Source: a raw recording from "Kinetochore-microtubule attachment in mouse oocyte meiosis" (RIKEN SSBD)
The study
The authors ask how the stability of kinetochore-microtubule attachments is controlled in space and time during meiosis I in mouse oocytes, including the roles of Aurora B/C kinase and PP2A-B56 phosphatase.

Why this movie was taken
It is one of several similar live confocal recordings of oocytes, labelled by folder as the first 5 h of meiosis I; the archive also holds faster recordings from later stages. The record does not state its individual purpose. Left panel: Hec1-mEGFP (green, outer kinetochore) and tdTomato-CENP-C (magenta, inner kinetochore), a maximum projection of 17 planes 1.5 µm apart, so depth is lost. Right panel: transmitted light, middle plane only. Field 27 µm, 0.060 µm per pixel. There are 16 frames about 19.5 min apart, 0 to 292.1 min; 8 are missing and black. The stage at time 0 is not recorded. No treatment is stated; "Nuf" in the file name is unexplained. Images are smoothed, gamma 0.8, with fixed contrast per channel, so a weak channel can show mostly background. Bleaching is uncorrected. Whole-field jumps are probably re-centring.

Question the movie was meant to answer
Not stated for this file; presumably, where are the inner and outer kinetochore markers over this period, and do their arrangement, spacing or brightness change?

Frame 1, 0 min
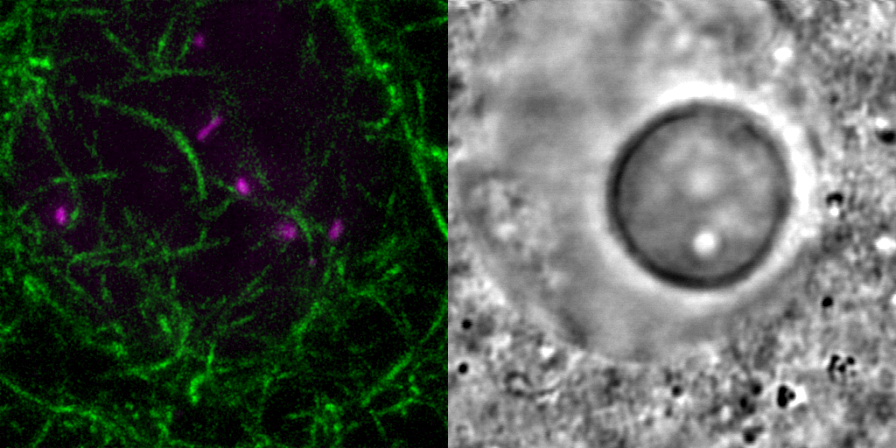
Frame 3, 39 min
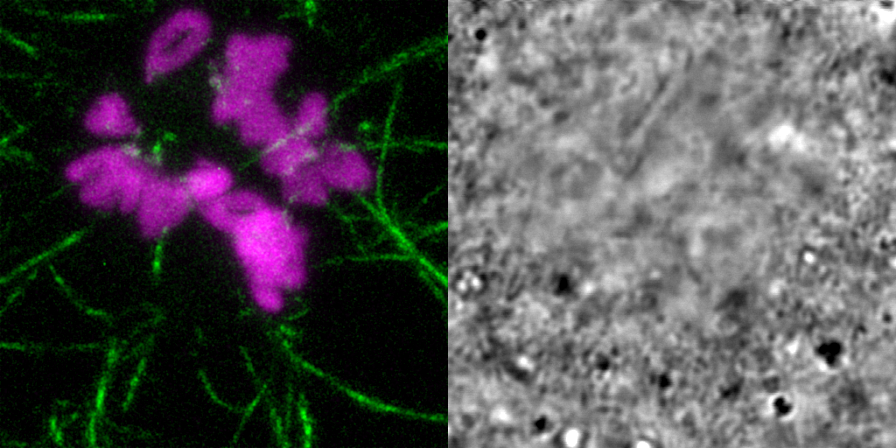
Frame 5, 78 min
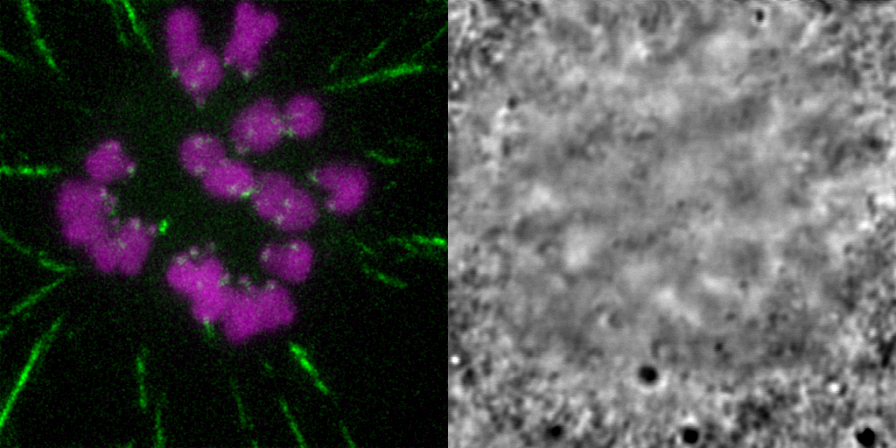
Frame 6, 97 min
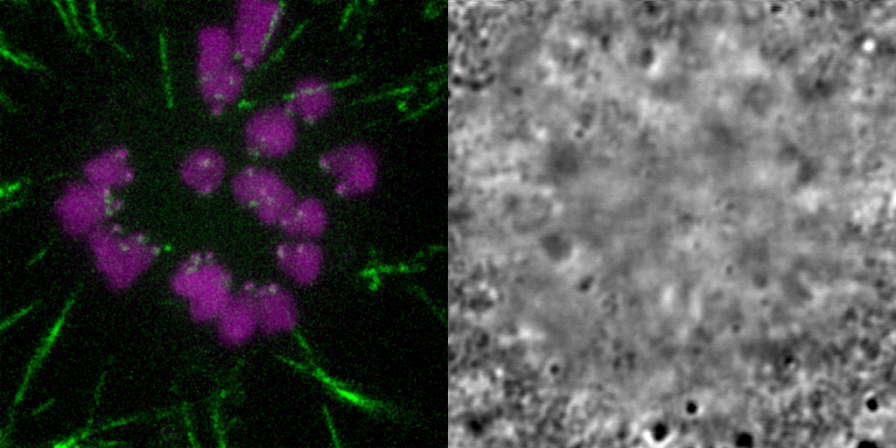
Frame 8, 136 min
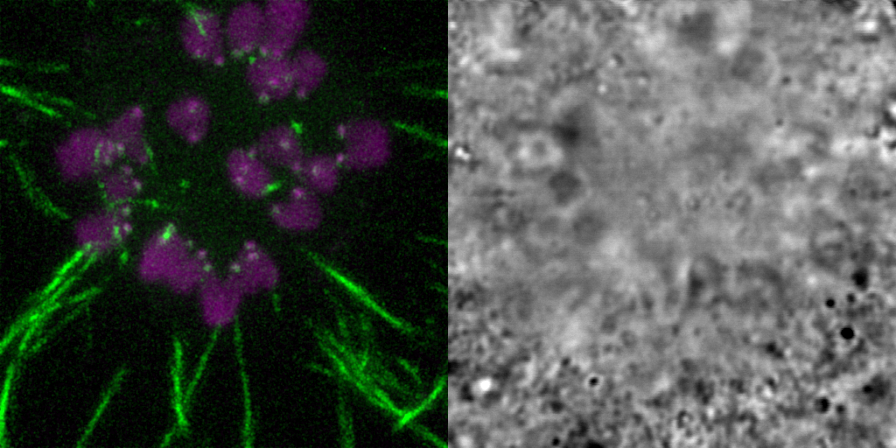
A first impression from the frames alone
Hec1 coats thick filaments in the cytoplasm but never visibly coats the spindle fibres. Seen: bright Hec1 filaments surround the nucleus and later the organelle-poor zone. At 292 min transmitted light shows dense parallel spindle fibres, yet Hec1 there is only haze plus kinetochore foci. If the filaments are microtubules coated by excess Ndc80 components, the densest microtubule array should be the brightest. So either the filaments are not ordinary microtubules (for example self-assembled Hec1/Nuf2), or Hec1 binding is suppressed near chromosomes. Known: Aurora kinases phosphorylate the Hec1 tail and lower its microtubule affinity. Inference: the filament-free zone could be a readout of a chromosome-centred kinase gradient acting on Hec1 away from kinetochores, which touches the study's own question.

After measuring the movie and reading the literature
Tagged Hec1 forms cytoplasmic filaments, not visible spindle fibres
In four of four mouse eggs filmed early in meiosis, a fluorescent kinetochore protein (Hec1) also lit up bright filaments in the cytoplasm, while the spindle showed only a smooth glow and kinetochore dots; what the filaments are made of and why the two regions differ was not tested.

The tests that would identify the filaments or the cause (tubulin marker, depolymerising drug, Hec1 tail mutants, Aurora inhibition, lower dose) do not exist in this dataset. The conclusion is therefore descriptive.

Mouse oocytes expressing Hec1-mEGFP should show kinetochore dots. Four of four early oocytes also show bright cytoplasmic filaments: curved networks around the nucleus, then roughly radial bundles. In the three with early nuclear breakdown they are nearly gone by 292 min. L23, which breaks down later, still gains thick filaments until 273 min.

On the spindle, Hec1 appears as haze plus kinetochore dots. The haze exceeds the surrounding cytoplasm in six of six movies, so "never visibly coats the fibres" must not become "does not bind them". I found no established fibre-aligned texture; injected 10% stripes were recovered. Against this, L8 showed a weak alignment of 2.7 standard errors at one scale. Maximum projection over 24 um can blur crossing fibres. The red channel also brightens over the spindle, so free protein in organelle-free space is possible.

Filaments avoid the chromosome zone in some oocytes only. Inside the chromosome hull lay 9% of filament length in main against 35% expected by area, 12% against 30% in L21, 36% against 44% in L17 and 17% against 19% in L23. Among objects over 2 um, L17 joins main and L21, but L23 still shows no depletion. Filaments above or below the chromosomes count as inside in a projection, so real depletion could be stronger.

This narrows the kinase-gradient idea. It also fails to explain why filaments later vanish from the whole field, and a growing organelle-free zone could displace filaments unaided. At 292 min, when transmitted light shows the fibres best, main has almost no cytoplasmic filaments to compare. The premise that the densest array must be brightest assumes unlimited Hec1 and equal bundling.

The most economical account, at about 55%, is decoration and perhaps bundling of cytoplasmic microtubules by excess Hec1, probably with co-injected Nuf2. Lattice binding is established and the same laboratory co-injects Ndc80 and Nuf2. Against it, summed signals show no clean movement of Hec1 from filaments to haze, and haze falls in L21; thick persistent rods also suit polymers without tubulin.

The source paper was not available; the record does not mention filaments. PMC7253481 is the nearest paper opened. What remains is a caution about this reporter: excess Hec1-mEGFP is not confined to kinetochores, and whether it alters microtubules deserves a test.

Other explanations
(a) Chromosome-centred Aurora gradient keeps Hec1 off nearby microtubules: about 12%. For: inside share well below area expectation in main and L21, and for long filaments in L17; tail phosphorylation lowers affinity. Against: no depletion in L23, 18% v 18%; none for all objects in 4 of 7 L17 frames; late loss is field-wide. A new spindle or organelle-free zone would also push cytoplasmic filaments outward without any kinase. A spindle Aurora A version is possible: NDC80 is phosphorylated by Aurora A-TPX2 at attached kinetochores in HeLa cells.
(b) Dilution: limited Hec1 spread over a dense spindle, smoothed by projection. Not exclusive of the best reading; about 50% as a reason for the smooth haze. It removes the premise that the densest array must be brightest. Against: no confirmed fibre texture.
(c) Haze is free Hec1 in organelle-free space: not excluded. Red also shows 2.6/0.7 in main 16, confounded by chromatin glow and clipping.
(d) Hec1/Nuf2 polymers without tubulin: about 20%. For: thick late rods, brightest in L23 (99th percentile 200-250). Against: early curved networks look like microtubules; untested.
(e) Display, focus or projection creates the filaments: under 5%, since they recur in 4 of 4 oocytes with little saturation. Projection can, however, create apparent overlap with chromosomes, sum or select haze through 24 um, and blur fibres.

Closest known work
Nearest opened: PMC7253481 (passages), same laboratory, mouse oocytes injected with Ndc80-mEGFP or Ndc80-sfGFP plus Nuf2. Same kind of reagent; passages found deal with kinetochores and beads, not cytoplasmic filaments. PMC7054225 (opened, passages): review of lattice binding, cooperativity and phosphoregulation; same mechanism, no oocyte filaments. PMC3030568 (opened, passages): EGFP-Hec1 in HeLa disrupts mitosis, while Hec1-EGFP does not accumulate; no filaments in passages read. PMC12056248 (opened, passages): HEC1-GFP and Ser69 mutants in mouse oocytes; no filaments in passages read. PMC10041653 (opened, passages): Aurora A-TPX2 phosphorylates NDC80. PMC12214816 (opened, passages): NDC80-9A/9D in mouse oocytes. PMC7363986 (opened, passages): summarises the source paper. PMC6436928, PMC11238089, PMC13132258: abstracts only, Ndc80 and non-spindle microtubules in neurons. Left as new: only the description of this reporter's cytoplasmic filaments and their time course in 4 oocytes.

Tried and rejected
A first angular-spectrum test seemed to show haze texture along spindle fibres in L8 and MII L1; with deeper masks, local high-pass, scan-axis removal and an envelope-matched null it fell to 2.7 and 1.6 standard errors and was absent at finer scale in L8. It is neither claimed nor excluded. Red haze as a free-protein control was inconclusive. Haze masks failed in main frame 8, L23 frame 15 and L21 frame 10 and were not used. Filament-to-haze transfer was not supported. A general chromosome-zone exclusion was narrowed after counting. The last literature search was refused because no searches were left.

